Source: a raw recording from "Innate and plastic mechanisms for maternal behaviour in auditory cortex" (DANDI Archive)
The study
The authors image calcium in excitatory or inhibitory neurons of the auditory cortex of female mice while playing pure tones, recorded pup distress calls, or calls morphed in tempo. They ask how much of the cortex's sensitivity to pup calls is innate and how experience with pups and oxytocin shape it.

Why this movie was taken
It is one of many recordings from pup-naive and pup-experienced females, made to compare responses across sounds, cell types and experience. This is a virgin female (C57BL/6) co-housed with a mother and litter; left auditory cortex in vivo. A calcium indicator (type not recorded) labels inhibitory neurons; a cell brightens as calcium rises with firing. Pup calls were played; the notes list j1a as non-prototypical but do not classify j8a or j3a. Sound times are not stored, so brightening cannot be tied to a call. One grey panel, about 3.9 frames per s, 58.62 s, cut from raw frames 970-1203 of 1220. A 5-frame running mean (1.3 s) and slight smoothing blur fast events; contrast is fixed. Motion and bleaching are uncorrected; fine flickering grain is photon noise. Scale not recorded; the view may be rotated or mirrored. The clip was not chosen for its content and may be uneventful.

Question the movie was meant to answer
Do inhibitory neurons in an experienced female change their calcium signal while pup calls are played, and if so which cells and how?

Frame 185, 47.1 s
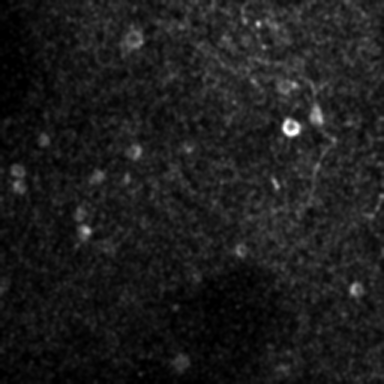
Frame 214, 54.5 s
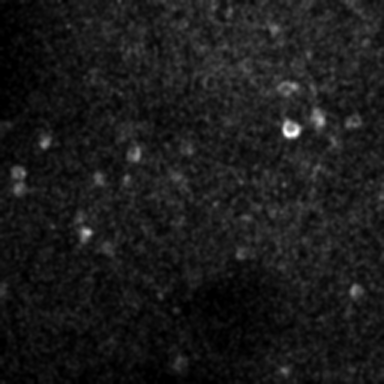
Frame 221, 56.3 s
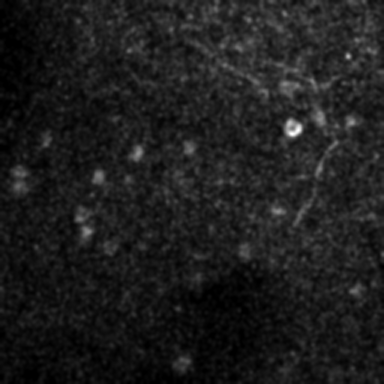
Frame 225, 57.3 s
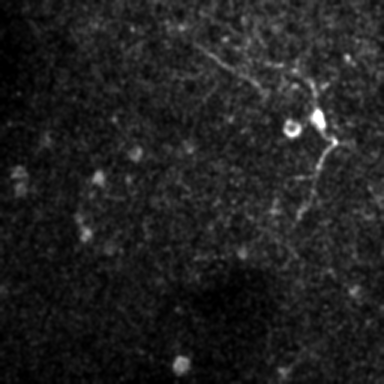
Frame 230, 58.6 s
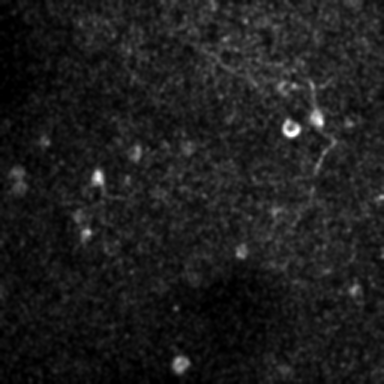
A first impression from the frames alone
A neuron silent through every depth excursion brightens nearly fivefold and holds. Seen: this soma is a faint round profile from 0 to about 56 s, including at 9.5 and 23.6 s when the same dendrites were in the plane. It then climbs over several averaged frames to a bright ring by 57.3 s and is still bright at 58.6 s, while the bipolar-like neuron's dendrites have already faded. Inference: a calcium rise from firing is the best explanation, because its outline is constant and its brightness no longer follows the plane. It starts within about 0.5 s of a large brain displacement, so arousal or movement is as plausible a trigger as a pup call.

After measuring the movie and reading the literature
A quiet inhibitory neuron fires once, late
One inhibitory cell in the hearing cortex of a mouse that had lived with pups stayed dim for 56 seconds, then brightened almost fivefold for about two seconds just after the brain shifted slightly; this is very probably a real but ordinary calcium signal, and its trigger cannot be known from the recording.

Inhibitory neurons in auditory cortex often fire in bursts, which a calcium indicator shows as a fast rise and slower decay of the soma. Did one cell near the lower edge do this at the end of the clip, or did a small brain movement carry it into view? The decisive tests, alignment to sounds and to a motion trace, cannot be run, and depth was not measured.

The brightening, one event in one cell, is there. The cell sits at 203 raw units (SD 34) for 55 s and reaches 989 by 57.6 s, 4.8 times baseline, unsaturated. Its round outline and width do not change. Of 16 somata, 3 are at least twofold up at the end; 13 are flat or dimmer.

Timing favours calcium. Undoing the five-frame mean, a method that a simulation supports to about 110 units per frame, puts the largest displacement at frames 221-223 and the main rise at 224, when the field had mostly returned; a partial rise at 222-223 does overlap the displacement. Two earlier displacements, one larger, never took the cell above 302. Against this reading, no earlier frame truly matched the late plane, and my regression from the rest of the field proved worthless under cross-validation (r = 0.004). In another mouse two cells brighten and dim with a six-pixel displacement. I hold a firing-related rise at about 90%.

The averaging makes a near-step look like a gradual climb, and the excerpt cuts off the decay. 'Holds' is therefore too strong: the signal is already falling at the last frame and is about half by 59 s. The bipolar cell is fading, not gone.

The trigger is untested. Two other somata rise in the same two seconds, and both were active at 10-13 s, hinting at a shared movement or arousal event. But this cell was silent at the other two displacements. Transient onsets near displacement are 8 of 18 with this cell (p = 0.052) and 7 of 17 without (p = 0.061), unstable across thresholds, and absent in three of three other movies. A response to a call is neither shown nor excluded. In a second clip of the same field the cell is visible and stays below 277.

Such transients are ordinary: 5 of 16 somata reach threefold here. State-linked firing of inhibitory cells is established by the same method in visual cortex (PMC5030095, a check, the nearest opened) and reported for auditory cortex (PMC8058405). The source paper could not be opened. Nothing demonstrated here is new.

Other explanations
1. Axial shift of the soma, or of another cell, into plane (about 7%): onset overlaps the displacement, depth was not measured, no truly matched earlier plane was found, and in EV44 two somata rise and fall with a 6 px displacement. Against: brightest after lateral recovery, same outline, flat in 2 of 2 earlier displacements, 13 of 16 somata not up.
2. Pup-call response (about 25% as trigger): calls were played and 3 of 16 somata rise together. Against: no sound times, one event, none in the second clip of the field.
3. Unrelated spontaneous firing (about 35% as trigger): large transients are common, 5 of 16 somata reaching 3x in this clip, so coincidence is easy.
4. Averaging, excerpting, display (<2%): the 5-frame mean turns a step into a ramp, so the 'climb over several frames' is largely its product, but it cannot make a fivefold rise; contrast is fixed, pixels unsaturated, a splice would affect all cells. The excerpt ends before the decay is complete, which produced the impression that the signal 'holds'.

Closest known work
Nearest opened: PMC5030095 (passages): two-photon calcium in VIP, SST and PV cells, many raised by locomotion depending on context. Same: large transients of single inhibitory cells linked to behavioural state. Differs: visual cortex, measured running, known subtypes. Left as new: nothing demonstrated, only a further unexplained example in auditory cortex of an experienced female.
PMC8058405 (passages): auditory cortex; running raises spontaneous rates on average; cites PV and non-PV interneurons increasing with movement. Differs: electrophysiology, no pup calls.
PMC6751373 (passages): auditory cortex; heterogeneous movement effects, some units elevated. Differs: tone clouds, electrophysiology.
PMC7318612 (passages): axial motion in running mice gives false signals, worst for structures under 1 µm. Bears on the artefact rival.
PMC8387235 (passages): co-housed virgins; auditory-cortex calcium by bulk photometry, not single inhibitory cells.
PMC7677212 (source): tried, not openable.

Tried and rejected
Predicting the cell from 15 components of the rest of the field: apparent r 0.73 was overfitting; blocked cross-validation gives r 0.004, so it says nothing about plane. Plane matching: matches barely better than typical, weak. Onsets against displacement: eight variants in the main movie without this cell, p 0.048-0.53, only one below 0.05 (4 onsets, uncorrected); three other movies negative. Saturation and outline checks: no artefact found. First registration run on the other movies returned nothing and was redone. Single-frame recovery assumes a flat baseline before frame 218; checked by simulation.

